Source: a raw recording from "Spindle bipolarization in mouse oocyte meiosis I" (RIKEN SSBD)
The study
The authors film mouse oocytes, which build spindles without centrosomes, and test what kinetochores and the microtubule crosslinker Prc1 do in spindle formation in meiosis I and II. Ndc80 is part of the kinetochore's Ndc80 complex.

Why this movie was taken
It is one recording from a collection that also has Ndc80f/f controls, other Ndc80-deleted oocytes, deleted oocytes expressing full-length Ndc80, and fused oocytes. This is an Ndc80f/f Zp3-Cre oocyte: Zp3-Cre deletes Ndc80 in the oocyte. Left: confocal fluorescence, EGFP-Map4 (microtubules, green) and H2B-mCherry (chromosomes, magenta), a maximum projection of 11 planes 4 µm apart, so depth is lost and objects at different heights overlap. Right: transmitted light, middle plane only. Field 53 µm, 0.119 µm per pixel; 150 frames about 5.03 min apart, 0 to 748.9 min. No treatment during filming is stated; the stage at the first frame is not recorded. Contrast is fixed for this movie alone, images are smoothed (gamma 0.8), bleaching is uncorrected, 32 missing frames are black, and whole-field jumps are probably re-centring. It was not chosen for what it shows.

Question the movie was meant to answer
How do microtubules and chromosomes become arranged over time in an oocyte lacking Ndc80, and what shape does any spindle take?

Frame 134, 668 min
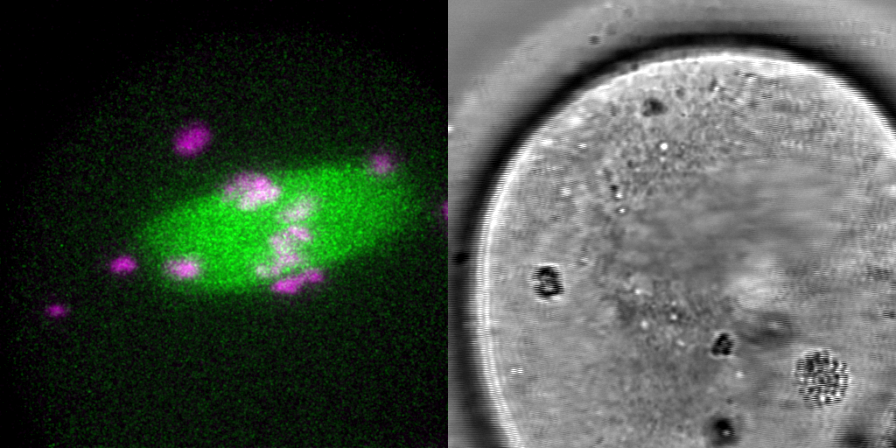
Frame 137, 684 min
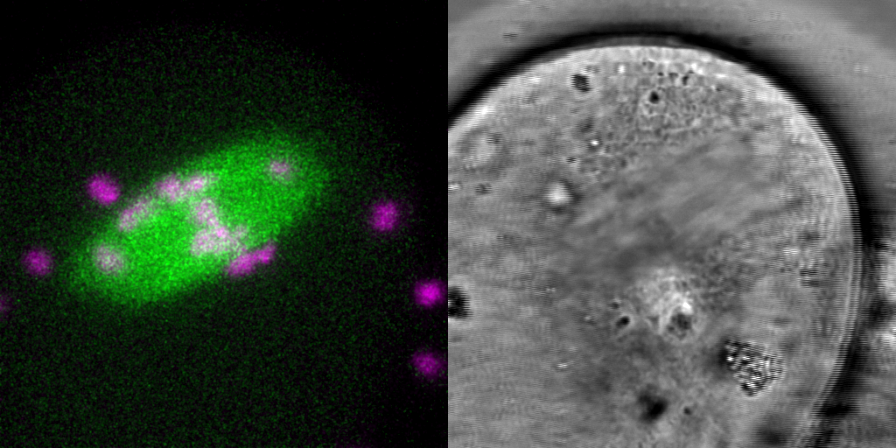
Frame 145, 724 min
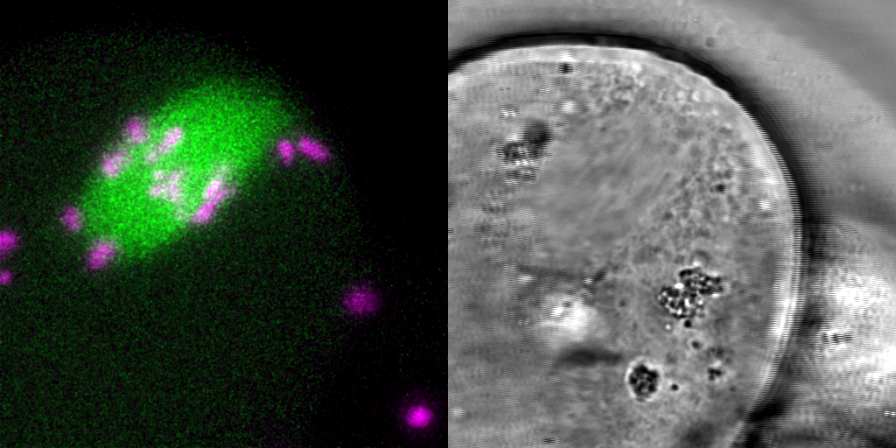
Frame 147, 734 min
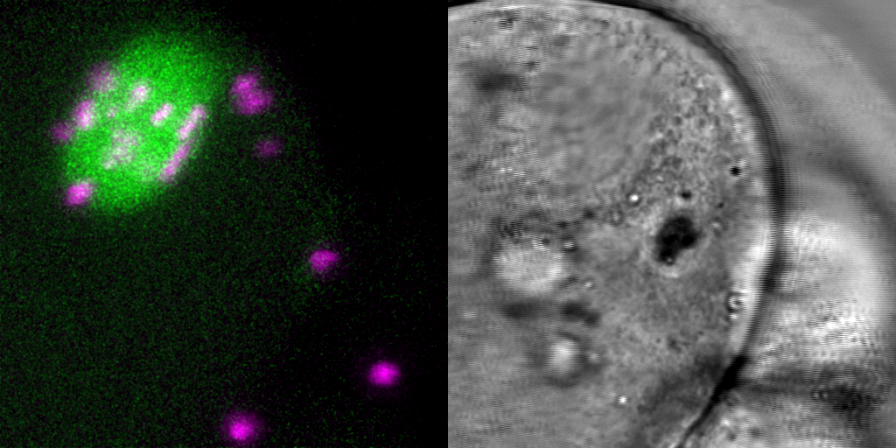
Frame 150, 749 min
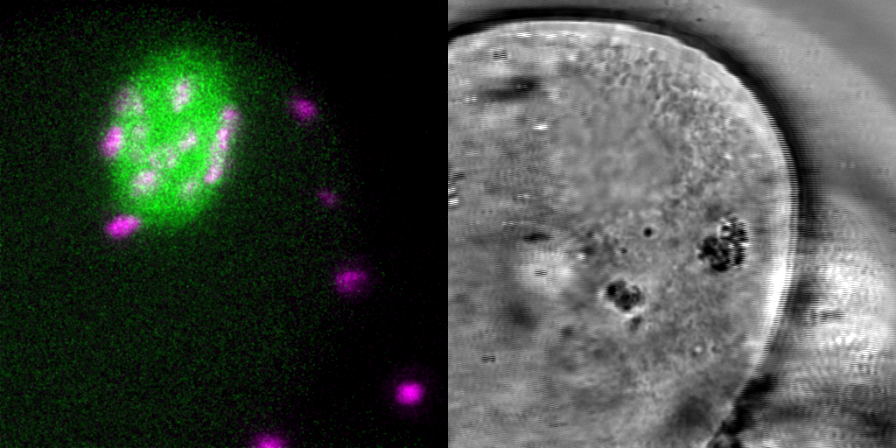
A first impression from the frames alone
The late spindle shortening may be real compaction, because axis-parallel chromosomes do not foreshorten with it. EGFP-Map4 shortens from about 32 µm (684 min) to about 22 µm (749 min), which the notes mainly read as tipping. Tipping alone would need a tilt of roughly 45° and should shorten axis-parallel rods to about 70% of their length. Instead, individual H2B-mCherry rods look as long and well resolved at 734 to 749 min as at 724 min. The end-to-end pair on one flank even lengthens to about 9 µm, and a smooth zone still marks the spindle in the mid-plane transmitted image. This suggests that an over-elongated spindle without Ndc80 contracts late, perhaps on reaching the cortex or when the balance of sliding and depolymerization changes. Rods sliding apart could still mask foreshortening of the pair.

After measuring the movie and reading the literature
Late spindle shortening is probably tipping, not shrinking
In one egg lacking Ndc80, the division spindle looks a third shorter at the end of the film, probably because it tips away from the image plane, as the spindle of another such egg visibly does and reverses, but depth was not kept, so a true shrinkage cannot be excluded.

The test that would settle this, the spindle's length in three dimensions, cannot be run on a projection, and the rod test came out partly against the view I favour. With that said, the late shortening is probably a viewing effect.

Mouse eggs without Ndc80 make a poor first spindle but often a bipolar second one. In this one egg the second spindle shortens in projection from about 32 µm (frame 140) to 21.5 µm (150), while becoming about 9% wider and 13% brighter and swinging through roughly 40°. By eye, the chromosome band opens into an oval, and chromosomes near the axis are more spread along it in the 5 short frames than in the 10 long ones, although the trend is not significant. A contracting spindle should draw them together.

The best control is 1 same-genotype second-meiotic spindle in the fusion movie. It goes from 42 to about 23 µm, shows its chromosomes as a ring, and recovers to 43 µm. While short it is wider and brighter and its near-axis chromosomes are more spread, by an amount like that in the main movie. So these features do not show compaction. A second deleted egg also shortens, without a clear cause. Simulated tilt of 55-60° gives the final length.

Several measurements do not fit. Rods shorten by only about 15%; 1 of 2 followed rods shortens and turns oblique, the other does not change overall, and both stay longer than simulated axis-parallel rods. Rods lying obliquely in depth could explain this, but that was not seen. The full-width shape of the chromosome group does not change in the main movie and changes the wrong way in the control. An earlier 24° swing came without shortening. The flank column lengthens, as tilt or sliding would both cause.

I put tipping as the main cause at about 70%, a comparable mixture at 15% and mainly real compaction at 12%. The projection itself could have produced the whole length change. What turns the spindle, and whether the cortex matters, are untested.

The nearest paper, PMC7253481, reports stable bipolar second spindles with misaligned chromosomes in 38 of 56 deleted eggs, measured in 3D; the passages read do not mention late shortening, and its figures could not be seen. Searches found no such report. Fitting the original z-stack for frames 137-150 would decide.

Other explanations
(a) Mainly real compaction, about 12%. For: rods incompletely foreshortened, width +9%, brightness +13%. Against: near-axis chromosomes do not draw together, and the tipping spindle of the fused movie shows the same sign of width and brightness change. 
(b) Tilt with a comparable true shortening, about 15%. Fits the lengths and the rods; cannot be separated without depth. 
(c) Anaphase-like event with chromosomes sliding apart, about 2%. For: longer flank column and greater near-axis spread. Against: no two groups, no cleavage, a smooth bipolar outline at the end. 
(d) Threshold, bleaching or field-edge artefact, about 1%. The change holds at two thresholds and only frame 148 meets the edge. Loss of one pole beyond the 40-µm stack is possible but would itself need tilt or movement in depth.

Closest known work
Nearest, PMC7253481 (opened): same genotype and film type; bipolar MII spindles with misaligned chromosomes, shapes measured in 3D. Differs: late shortening is not reported in the parts read. What is left as new: only the projected shortening of this spindle, which is probably viewing angle. 
PMC8448345 (opened by keyword with no matching passage; abstract read): MII spindle held parallel to the cortex and rotating after fertilization; a precedent for reorientation, but in fertilized or activated eggs. 
PMC5342138 (opened by keyword; only a reference title on spindle length matched): Spc24 depletion with defective attachments; no late compaction seen. 
PMC12457643 and PMC12214816 (not opened, search openings only): Kif11 and MPS1 in oocyte spindle bipolarization.

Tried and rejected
Brightness and width as tests of compaction: rejected, since the tipping spindle of the fused movie changes in the same direction, and the rescue spindle brightens from 0.69 to 0.87 at nearly constant length, 27-29 µm. 
Axial spread of all chromosomes in the mask: uninformative in the main movie and opposite to a simple tilt prediction in the fused movie (rho +0.36); repeated with one measure in both movies, where the near-axis version fits tilt (fused rho -0.46, p 0.005; main rho -0.44, p 0.09) and the full-width ratio does not. 
Circle fit for distance to the cortex: too rough (radius 25.9-29.5 µm); contact with the cortex as a trigger is untested. 
Rigid-body reconstruction from tracked chromosomes: not run, as identities are not secure at 5-min steps. Rod foreshortening in the fused movie: not run, pixels of 0.474 µm are too coarse. 
Mid-plane smooth zone: a tilted ellipsoid is still cut by that plane, so its persistence does not discriminate (geometry).

